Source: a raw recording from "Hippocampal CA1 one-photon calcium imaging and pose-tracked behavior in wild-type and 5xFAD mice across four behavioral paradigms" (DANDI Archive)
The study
The collection was made for asking how CA1 cells represent place, movement, objects and context across days, genotypes and treatments (saline or the NMDA-receptor blocker MK-801). This is one of 201 sessions from 47 mice and was not chosen for what it shows.

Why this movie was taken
It is day 1 of 3 in a round 98 cm open field. Mouse F08 is a freely moving 12-month-old male 5xFAD (Alzheimer's model); MK-801 came only on day 2. A head-mounted miniscope views dorsal CA1 through a GRIN lens; GCaMP6s brightens as calcium rises in active neurons. Left: fluorescence. Right: local dF/F above each pixel's 30th percentile, diffuse background subtracted, black 0 to white +29.5%; field-wide changes show only on the left. Pixels 2.48 µm. The clip is 59.43 s, from 375 s into the session, 178 frames about 0.34 s apart, each averaging 10 raw frames, so fast changes are blurred. The source is motion-corrected, lossily compressed video. Two-second mean speed is 3-20 cm/s; rearing is scored at 36.1-38.9 and 39.5-40.1 s, centre zone at 29.7-32.1 s. The animal is not shown.

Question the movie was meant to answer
Which CA1 cells change in calcium signal during exploration, when, and is there any relation to the mouse's location, speed or rearing?

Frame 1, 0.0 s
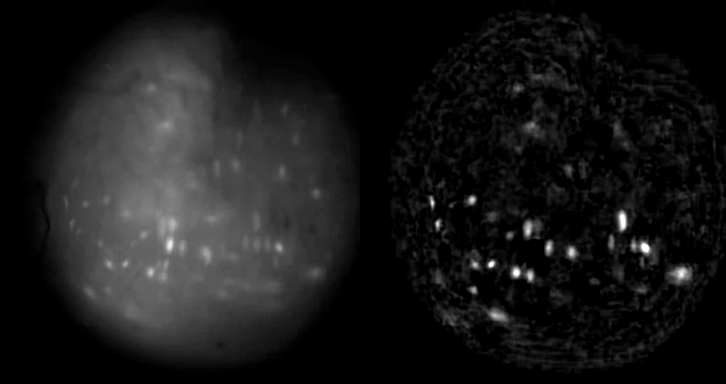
The tissue is dorsal CA1, where pyramidal neurons form a thin sheet of cell bodies beneath the lens. When one fires a burst, calcium enters through voltage-gated channels and, at its synapses, NMDA receptors. GCaMP6s binds that calcium and brightens, then dims over a second or more as calcium is cleared, so each signal outlasts its spikes. In other work, many CA1 cells fire in particular places, modulated by speed and theta rhythm, with only a minority active at once; in amyloid models this tuning is often degraded and some cells become hyperactive. This session, before any MK-801, asks which cells are active as the mouse explores.

Already a sparse group is active: roughly 15 to 20 compact, soma-sized sources sit above their own baselines, mostly in a band across one half of the field. Several other cells visible in raw fluorescence, in the darker sector, show little dF/F, so they are resting with visible baseline indicator. The broader, weaker patches are probably out-of-focus cells or neuropil. The band probably reflects where the cell layer is in focus and labelled, rather than a functional cluster. One frame cannot say whether calcium is rising or decaying, and neighbouring active cells need not share a place field.

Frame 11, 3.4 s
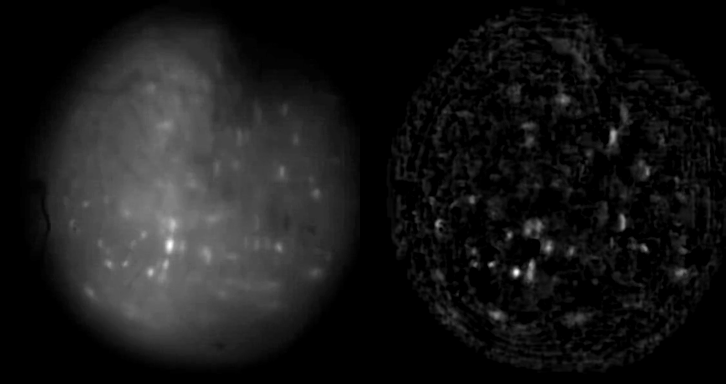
The cells active at the start are mostly quieting. Over 3.4 s, signal falls gradually in the elongated cell and its round neighbour near the darker sector, and in much of the rest of the band. This fits GCaMP6s decay after earlier bursts, as pumps and exchangers clear calcium; with dimming this slow, some firing may have continued. One soma in the band stays bright while most others fade, so a focus shift alone is a poor explanation, though it could contribute to the shared dimming.

Other cells take over briefly. A broad two-lobed patch in the hazier tissue rises by 2.4 s and has largely faded by 3.4 s, probably out-of-focus cells or neuropil. By 3.4 s, a compact cell in the darker, previously quiet sector has switched on, also brightening in raw fluorescence. Such turnover would suit place coding, but without position it shows only changing membership. The brightest raw cell has almost no dF/F: it is steadily bright, perhaps from strong expression or high resting calcium.

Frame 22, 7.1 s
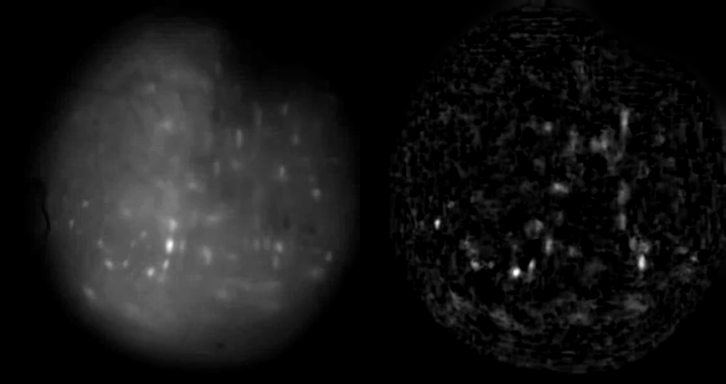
The elongated cell near the darker sector, bright at 0.0 s, fires again before it has fully reset. It had sunk to under half the display limit by 3.4-4.0 s, jumps back by 4.4 s, holds until about 5.7 s and then fades to about a third of the limit by 7.1 s. The fast rise and slower fall fit burst calcium entry followed by clearance and GCaMP6s unbinding; a single decaying tail could not rise again.

Cells in the darker sector proper fire more briefly. The compact cell that was on at 3.4 s is almost back to baseline by 4.7 s, and an elongated one farther in peaks near 6.4 s and is already dimming by 7.1 s. A small source just below the band's round soma switches on at 6.4 s and is bright at 7.1 s, when the round soma itself is only moderate.

In the band, the soma that earlier seemed to stay bright dims by 4.7 s, then rebounds strongly by 5.4 s while its elongated neighbour changes less. Fresh firing explains that better than a shared focus shift.

Staggered onsets would suit a mouse crossing successive place fields, but one pass without position cannot show it. No rearing or centre visit is scored here.

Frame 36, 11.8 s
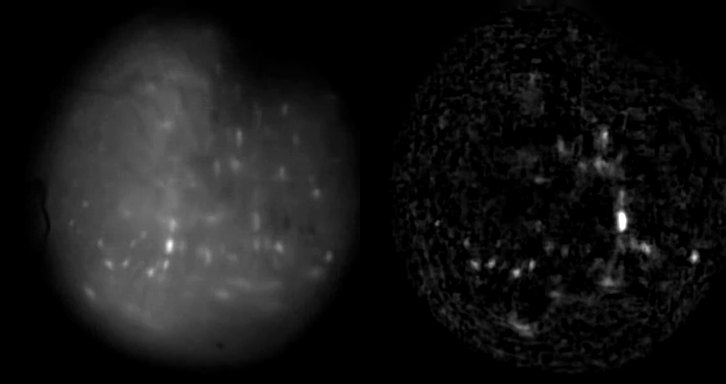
The elongated cell near the darker sector begins its third and strongest event so far. It stays weak to moderate through 9.4 s, jumps to near the display limit by 9.7 s and remains there at 11.8 s, brightening in raw fluorescence too, to roughly 40% above baseline. A plateau this long probably means repeated bursts adding calcium faster than the cell clears it, although saturation and slow GCaMP6s could hide a fall. Having fired at the start, at 4.4 s and now at 9.7 s, the cell returns to activity every 4-6 s. The fainter source just beyond it stays weak, so this is not a shared local brightening.

Meanwhile, two neighbouring somata in the band are strong together near 8.7 s, then dim, and the small cell at the opposite edge fades after about 8 s. The small source below the round soma decays by 8.7 s, returns at 9.4 s together with a soma at the field edge, and both fade by 11.1 s. Their shared return comes just after the whole raw field dims, so focus or haze changes could contribute. At 11.8 s the round soma and the edge soma rise together.

The strong cell could be in its place field, but that needs position. No rearing or centre visit accompanies it.

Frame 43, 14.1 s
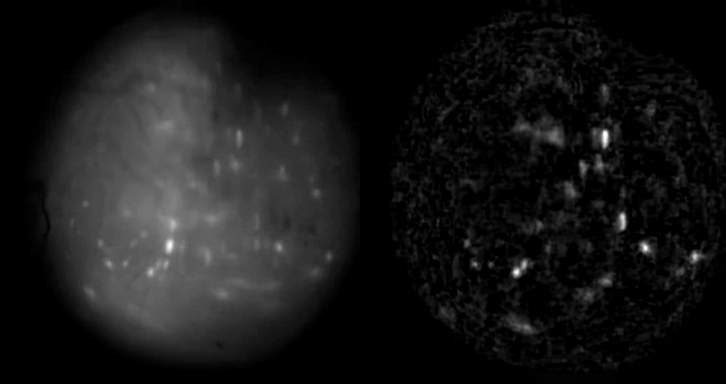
The strong elongated cell near the darker sector has probably slowed its firing, and others are taking over. Its signal stays near the display limit until about 12.4 s, then declines steadily, in raw fluorescence to about half its peak by 14.1 s, as expected when calcium clearance and GCaMP6s unbinding outpace new entry. As it fades, a second elongated cell, deeper in the darker sector, climbs from moderate at 11.8 s to its peak near 12.8 s, in raw fluorescence too, and is only slightly weaker by 14.1 s. The round soma beside the fading cell, on since 11.8 s, strengthens by 12.8 s and stays bright: it had been strong at 0.0 s, so this is a renewed event.

A small soma near the steadily bright raw cell jumps at 12.4 s and then slowly dims, while its immediate neighbour rises around 13.4 s and other nearby cells fade. Opposite changes side by side argue for separate firing rather than a shared focus shift. A diffuse patch growing in the hazier tissue from 13.8 s is probably neuropil or out-of-focus cells.

This handover would suit overlapping place fields, but remains untested without position; no rearing or centre visit accompanies it.

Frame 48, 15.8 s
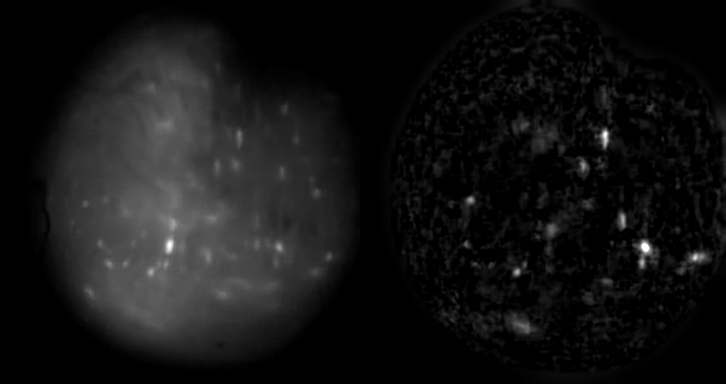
Activity shifts to cells at the band's end beside the darker sector. The round soma there strengthens through 14.8 s and is near the display limit from 15.1 s, brightening in raw fluorescence too, so it is probably firing fresh bursts. Its elongated neighbour declines throughout, arguing against a shared focus gain. The small source just below the round soma reappears at 15.4 s and persists. It was also bright at 9.7 s, when the round soma was almost silent, so it is a second cell rather than the soma's dendrite or scattered light. The soma near the field edge also rises by 15.1 s, then eases slightly.

The adjacent pair near the steadily bright raw cell fades over the same time, and the darker sector's elongated cell dims slowly, as expected if calcium clearance now outpaces entry. The diffuse patch in the hazier tissue mostly fades as well. At 15.8 s a soma on the opposite side of the field, last active at the start, switches on again. It does so as the whole raw field dims, so less haze or a focus change could help reveal it. Cells far apart can thus join within a second of each other, so activity is not spreading as a local wave.

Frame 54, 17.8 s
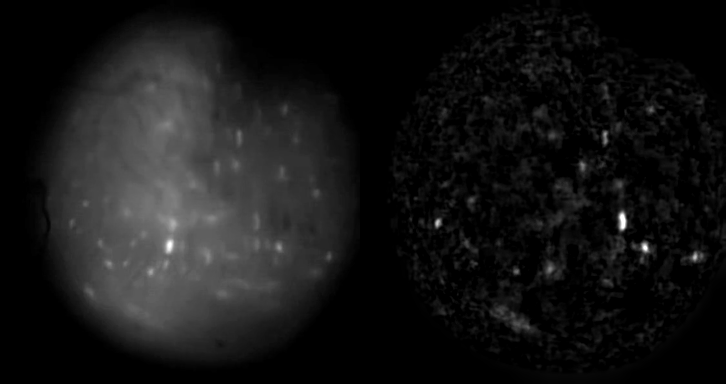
The elongated cell at the band's end fires its fourth event of the clip. It has decayed to about half the display limit by 16.5 s, rises at 16.8 s and is near the limit from 17.1 s, brightening in raw fluorescence too. This step is much faster than its preceding decline, so new calcium entry, probably from a cluster of spikes, fits best. Coming 4-7 s after its previous onsets, it shows a cell that keeps being driven rather than one that fires once. The round soma beside it shrinks and dims over the same time, again arguing against a shared focus gain. The small cell below the round soma fades too and is nearly gone by 17.8 s.

The opposite-side soma that switched on at 15.8 s fades from 16.5 s, a short event, and a soma farther out, active until about 11 s, returns at 17.5 s and is bright at 17.8 s. The darker sector's elongated cell keeps dimming, consistent with calcium clearance. A diffuse patch in hazier tissue rises and fades around 16.1-16.5 s, probably neuropil or out-of-focus cells. No rearing or centre visit accompanies these changes.

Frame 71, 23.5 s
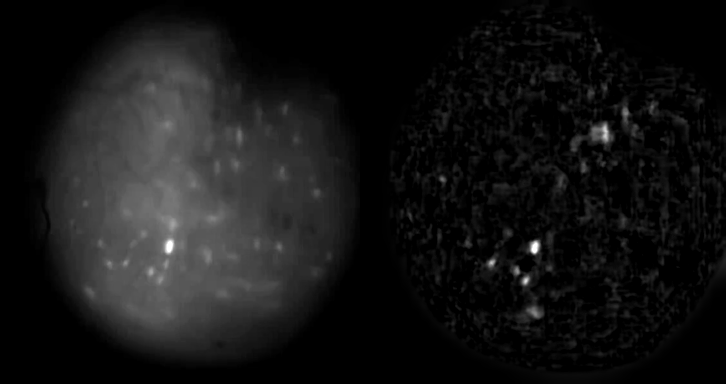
The brightest raw cell leaves its resting state. It switches on at 18.5 s, is moderate at 18.8 s, nears the display limit by 19.5-19.8 s, eases around 22.5 s and strengthens again by 23.5 s. Its high baseline may reflect strong expression or resting calcium, but its calcium is clearly modulated. Several seconds of elevation probably mean repeated bursts. Small neighbouring somata join later, one by 20.8 s and others by 22.5-23.5 s. Scattered light from the bright cell explains this poorly, since they are distinct spots with their own timing.

Meanwhile the elongated band cell declines over about 5 s and is down to a fifth of the display limit by 23.5 s, slow enough that some firing probably slowed its decay. The round soma brightens briefly again at 19.1-19.5 s, and the small cell below it refires just after, at 19.5-19.8 s, without matching it in brightness; both fade by about 21-22 s. In the darker sector, the elongated cell last strong at 13-16 s jumps at 23.2 s together with the source beside it, so they form a broad patch at 23.5 s. Renewed firing of both is likely, with some out-of-focus light. No rearing or centre visit is scored.

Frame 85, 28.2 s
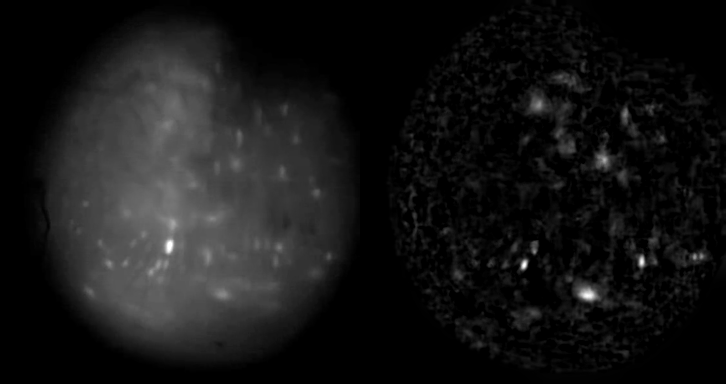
The long event in the brightest raw cell is ending. It stays strong through 24.2 s, then falls in steps to only weakly above baseline by 28.2 s, so clearance now probably outpaces calcium entry, with some firing slowing the decay. The small neighbours that joined it fade sooner. A soma between them and the bright cell, brief at 13-15 s, climbs from 27.5 s and is bright at 28.2 s, again suggesting separately timed cells rather than scattered light.

Across the field, the edge soma rises from 24.5 s, peaks at 26.9-27.2 s and is fading by 28.2 s. The small cell below the round soma, weak from 24.2 s, jumps near the display limit at 27.2-27.5 s, probably a fresh burst on modest earlier activity. The round soma above it is dark throughout, which confirms that they are two cells.

At 28.2 s a larger source, building from 27.5 s, brightens sharply, in raw fluorescence too, probably one or more slightly out-of-focus cells. Softer patches rise with it elsewhere, so shared neuropil input or a focus shift could contribute to those. The darker sector's broad patch has faded. Several of these onsets fall as the mouse is scored leaving the wall at 27.5 s, but a single departure cannot establish a link.

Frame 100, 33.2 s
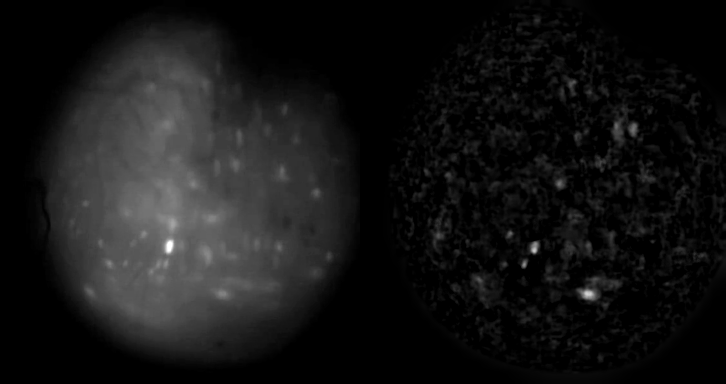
Activity persists in a few cells through the one scored centre visit (29.7–32.1 s), while others turn over. The large source that brightened at 28.2 s stays strong to 30.2 s, sags near 30.6 s, recovers by 31.2 s and eases again by 33.2 s; the recovery points to repeated firing of one or more cells rather than one slow decay. The soft patches that rose with it are mostly gone by 30.9 s, so shared neuropil input or focus cannot explain its persistence.

The brightest raw cell, which seemed to be finishing, rises again modestly by 29.9 s and strongly by 30.9 s, then weakens slightly by 33.2 s: probably renewed bursts. Its active neighbour stays bright until about 32.2 s, and a third small soma peaks near 29.9 s. The soma that jumped at 27.5 s drops sharply between 29.9 and 30.9 s, while the edge cells peak at 30.9 s, then fade. A darker-sector cell emerges at 30.9 s and persists.

The brightest cell's rise overlaps the visit, but its earlier long event did not, and one visit cannot establish centre tuning.

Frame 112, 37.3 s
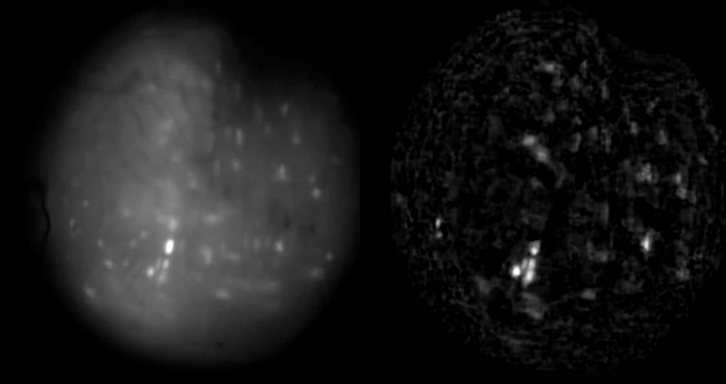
The cluster beside the brightest raw cell becomes active again, but separately from it. One small soma, strong through the first 15 s, switches on by 34.6 s and stays bright, probably through repeated bursts, while the brightest cell itself falls to baseline. By 37.3 s the brightest cell and the elongated sources between them strengthen together, in raw fluorescence too. The soma's onset precedes rearing (36.1 s), so rearing did not start its activity.

Other cells turn over before rearing. Two adjacent sources near the darker-sector border peak by 34.6 s and are mostly gone by 35.3 s. At 35.3 s the band's round soma, the edge soma and, more weakly, a broader source between them jump together, with a soma at the opposite edge joining by 35.6 s. The edge soma fades within about 1.5 s, while the round soma dips, then strengthens. The large source dims steadily after 33.9 s, ending its long event as calcium clearance outpaces entry.

During rearing, soft patches and a curved streak appear in the hazier tissue as the whole raw field brightens. These could be neuropil activity, but movement or a focus shift may contribute, including to the cluster's late joint rise. One rear cannot establish tuning.

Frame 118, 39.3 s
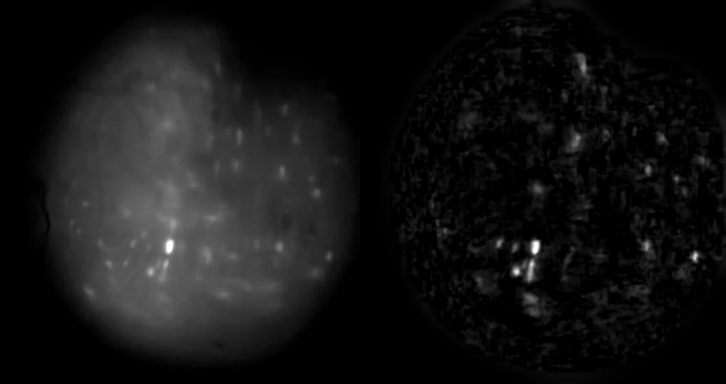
The brightest raw cell intensifies late in the first rear, probably through fresh bursts. It is moderate through 37.9 s, jumps towards the display limit at 38.3 s and stays there past the rear's end at 38.9 s. The round soma and elongated sources beside it dim by 39.3 s, so a focus shift alone no longer explains the cluster well. Two small neighbours emerge at 38.9–39.3 s.

Elsewhere, the band soma that was strong at 37.3 s falls to weak signal by 38.3 s, and an edge soma beyond it switches on at 38.6 s, in raw fluorescence too, probably firing its own burst. Sources near the darker-sector border build from about 38 s and persist, while several darker-sector patches shrink by 39.3 s.

The curved streak is gone by 38.3 s, while the mouse is still rearing, so it does not track the whole rear; neuropil activity or brief tissue movement both remain possible. The brightest cell's earlier long events came without rearing, so rearing is not required for its activity.

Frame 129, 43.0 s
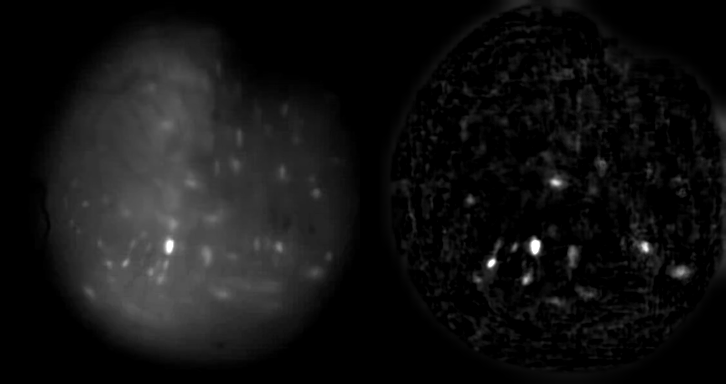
The brightest raw cell keeps its calcium high well after rearing ends, probably through repeated bursts, though display saturation hides any variation. It stays near the limit throughout, while the round soma and elongated source beside it weaken by 41.0 s. Part of that group brightens again by 43.0 s, so these neighbours do not simply follow the brightest cell.

Across the field, the round soma at the band's end rises from 39.3 s and nears the limit at 39.6 s, as the short second rear begins (39.5–40.1 s), and the broader source nearer the edge joins it. Both outlast the rear by almost 3 s, so slow decay or continued firing is possible. The same soma fired at 0.0, 12-17 and 35.3 s, and the broader source was on with it at 0.0 and 35.3 s, all without rearing. Rearing is therefore not required for either, and one coincidence cannot establish rear tuning. The edge soma active at 39.3 s is fading, and the darker-sector border sources dim gradually.

A small soma beyond the cluster fires by 42.3 s, well after rearing, and is bright in raw fluorescence at 43.0 s. Another source appears abruptly by 42.6 s as the raw field dims, so a focus shift could contribute to that one.

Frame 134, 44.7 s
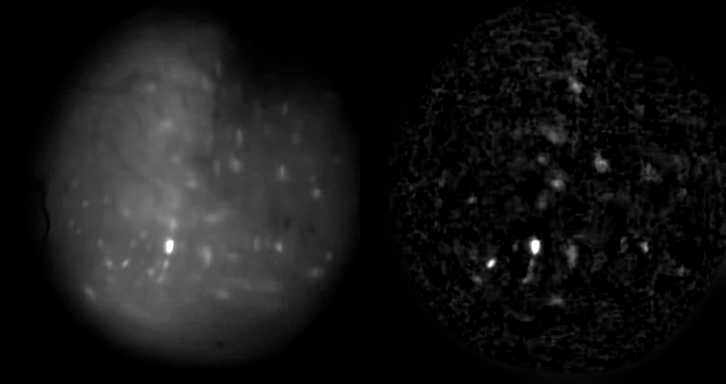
The pair that became active around the second rear is now shutting down. The round soma across the field dims steadily and the broader source nearer the edge is almost gone by 44.7 s, probably because calcium clearance and GCaMP6s unbinding now outpace entry. Their slow fade, 4-5 s after rearing, suggests some firing outlasted the rear. The brightest raw cell stays at the display limit, so repeated bursts probably continue, while the soma beyond the cluster stays bright with only slight dimming.

The source that appeared abruptly by 42.6 s persists and fades gradually while the raw field brightens again, so a momentary focus shift alone now looks less likely. Softer patches join beside it at 43.6 s and weaken by 44.3 s, when another appears farther out in the hazier tissue; these may be neuropil or out-of-focus cells. A darker-sector cell near the border builds until about 44.0 s and holds, probably on new bursts. No rearing or centre visit accompanies this handover.

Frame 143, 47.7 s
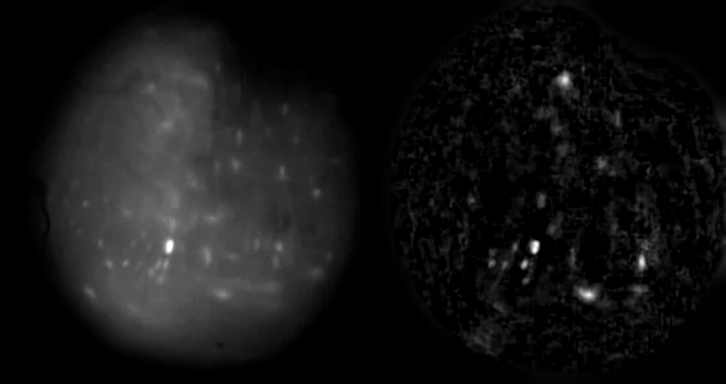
The brightest raw cell's long event is starting to wane, while its small neighbours fire separately. The cell stays near the display limit through 47.0 s, then shrinks and weakens slightly by 47.7 s, so calcium entry has probably slowed. Two compact sources beside it stand out by 46.3 s from what had been a faint streak, and they persist as the soma beyond the cluster fades steadily. Those opposite trends favour separate cells over a shared focus change.

In the darker sector, the border cell peaks near 45.7 s as an elongated cell switches on. That second cell peaks around 46.3 s and is nearly gone by 47.7 s, probably after one brief burst.

By 47.7 s three widely separated sources have brightened: a broad one in the band, a compact soma nearer the edge and one in the hazier tissue. The broad source also brightens in raw fluorescence, favouring fresh firing; because the raw field dims, a focus shift could contribute to the others. No rearing or centre visit is scored.

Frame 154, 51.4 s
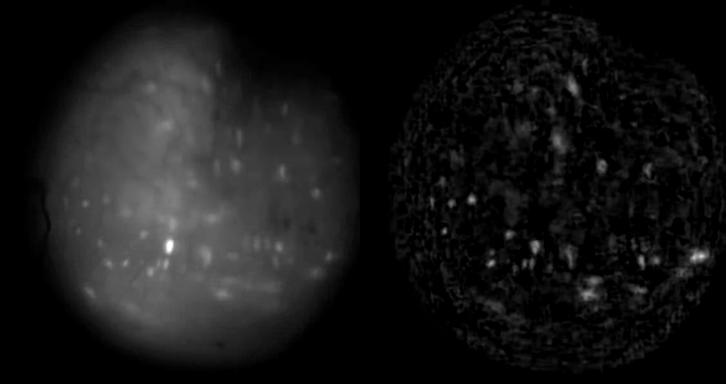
The brightest raw cell falters, recovers and then falls. It sags to about 60% of the display limit by 48.7 s, rebounds by 49.4 s, probably on a fresh burst, then drops to a modest signal by 50.7-51.4 s as clearance outpaces calcium entry. One compact neighbour peaks near 48.3 s, while the bright cell is sagging, and fades by 49.7 s, again on its own schedule. The broad band source also declines, and the source in the hazier tissue is nearly gone by 49.0 s.

Two adjacent sources at the field edge take over in sequence. The inner one rises at 49.0 s and peaks near 49.7 s; the outer, faint until then, peaks around 50.7-51.0 s as the inner fades. These opposite trends suggest two separately firing cells, though slight tissue movement between them is possible.

Several small somata on the opposite side appear together by 49.0 s and persist, looking crisper in raw fluorescence. They do so as the mouse has nearly stopped (3-4 cm/s) and the raw field dims, so either a quiet-state input or a focus or haze change may explain their shared onset. Two darker-sector cells also emerge late. No rearing or centre visit is scored.

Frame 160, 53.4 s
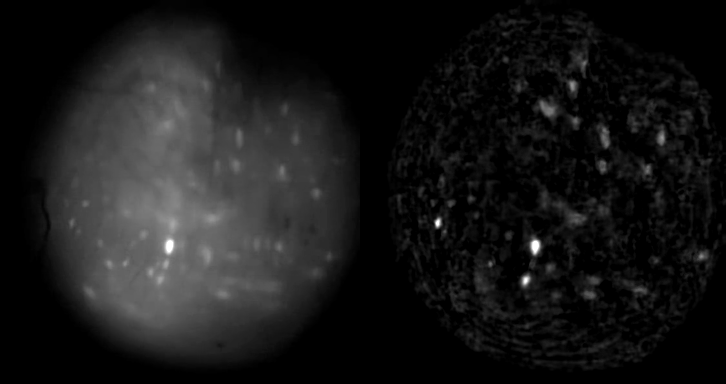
The brightest raw cell starts a new event, probably with fresh bursts, without having returned fully to baseline. Its signal is moderate through 52.0 s, then climbs to the display limit by 53.1-53.4 s. A small soma beyond it, only faint at 53.1 s, jumps at 53.4 s, in raw fluorescence too. A faint streak runs between them, perhaps a process or scattered light, but the later, abrupt onset favours a separate cell.

In the hazier tissue by the darker sector, a compact source peaks near 51.7 s; a broader neighbour appears at 52.0 s, peaks at 52.4 s and fades more slowly, as expected for calcium clearance after a short burst. A soma on the opposite side fires by 53.1 s, and two elongated darker-sector cells build by 53.4 s.

The small somata that appeared together at 49.0 s dim together by 52.4 s as the raw field rebrightens and the mouse runs again. That strengthens the case for a focus or haze contribution, though activity tied to the pause would look similar. No rearing or centre visit is scored.

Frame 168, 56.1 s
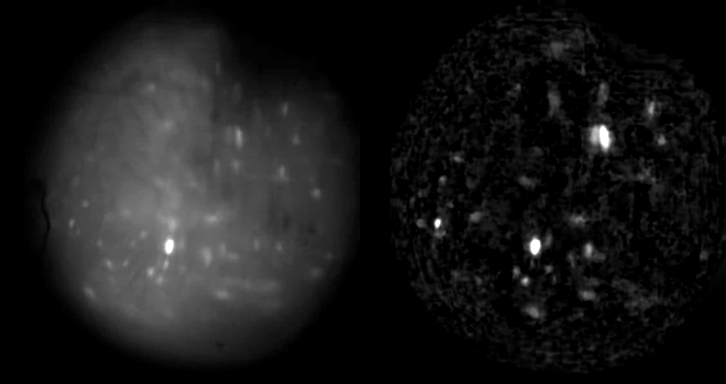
The elongated darker-sector cell that peaked at 12.8 s and returned at 23.2 s now fires strongly again. It wavers at about half the display limit through 55.1 s, jumps at 55.4 s and is at the limit by 55.7 s, brightening in raw fluorescence by about 40%, so a cluster of spikes probably drove rapid calcium entry. The fainter source beside it, which also accompanied the earlier events, is already visible from 54.4 s, when the two are similarly weak. That timing favours a second active cell, although scattered light or slight tissue movement may add to its later brightening. The other elongated cell that was building fades by 54.4 s as a cell farther out emerges, so the sector's cells do not rise together.

The brightest raw cell stays at the display limit, probably through repeated bursts, while the soma beyond it dims gradually, as expected if calcium clearance outpaces entry. A small neighbour of that soma appears by 55.1 s and persists, and a band source, silent until now apart from weak signal, joins at 56.1 s. No rearing or centre visit is scored.

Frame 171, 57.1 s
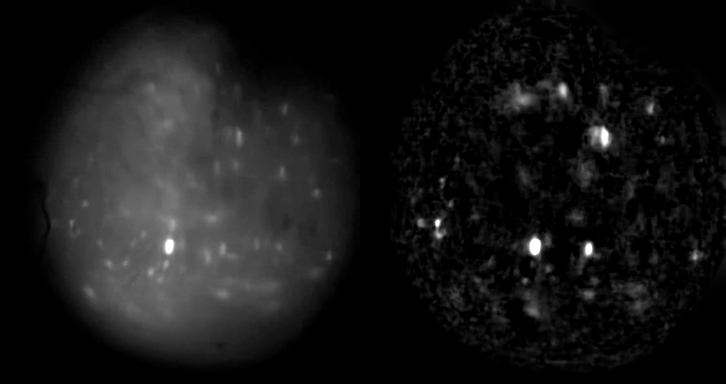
The band source that joined at 56.1 s now fires strongly. It climbs from moderate to bright by 56.4 s and is near the display limit from 56.7 s, brightening in raw fluorescence too, so a fresh burst probably drove rapid calcium entry. Over the same second, the strong darker-sector cell and the source beside it shrink and dim slightly, as expected if their burst has slowed and clearance is beginning to outpace entry. The brightest raw cell stays at the display limit, while the two small somata beyond it fade; these opposite trends argue against a shared focus gain.

At the field edge, a small cell appears by 56.7 s and persists, also visible in raw fluorescence. On the opposite side, a companion of the active soma there strengthens. At 57.1 s a compact source and a diffuse patch appear together in the hazier tissue near the darker-sector border, probably a cell with neuropil or out-of-focus signal, though one frame cannot exclude a focus shift. No rearing or centre visit is scored.

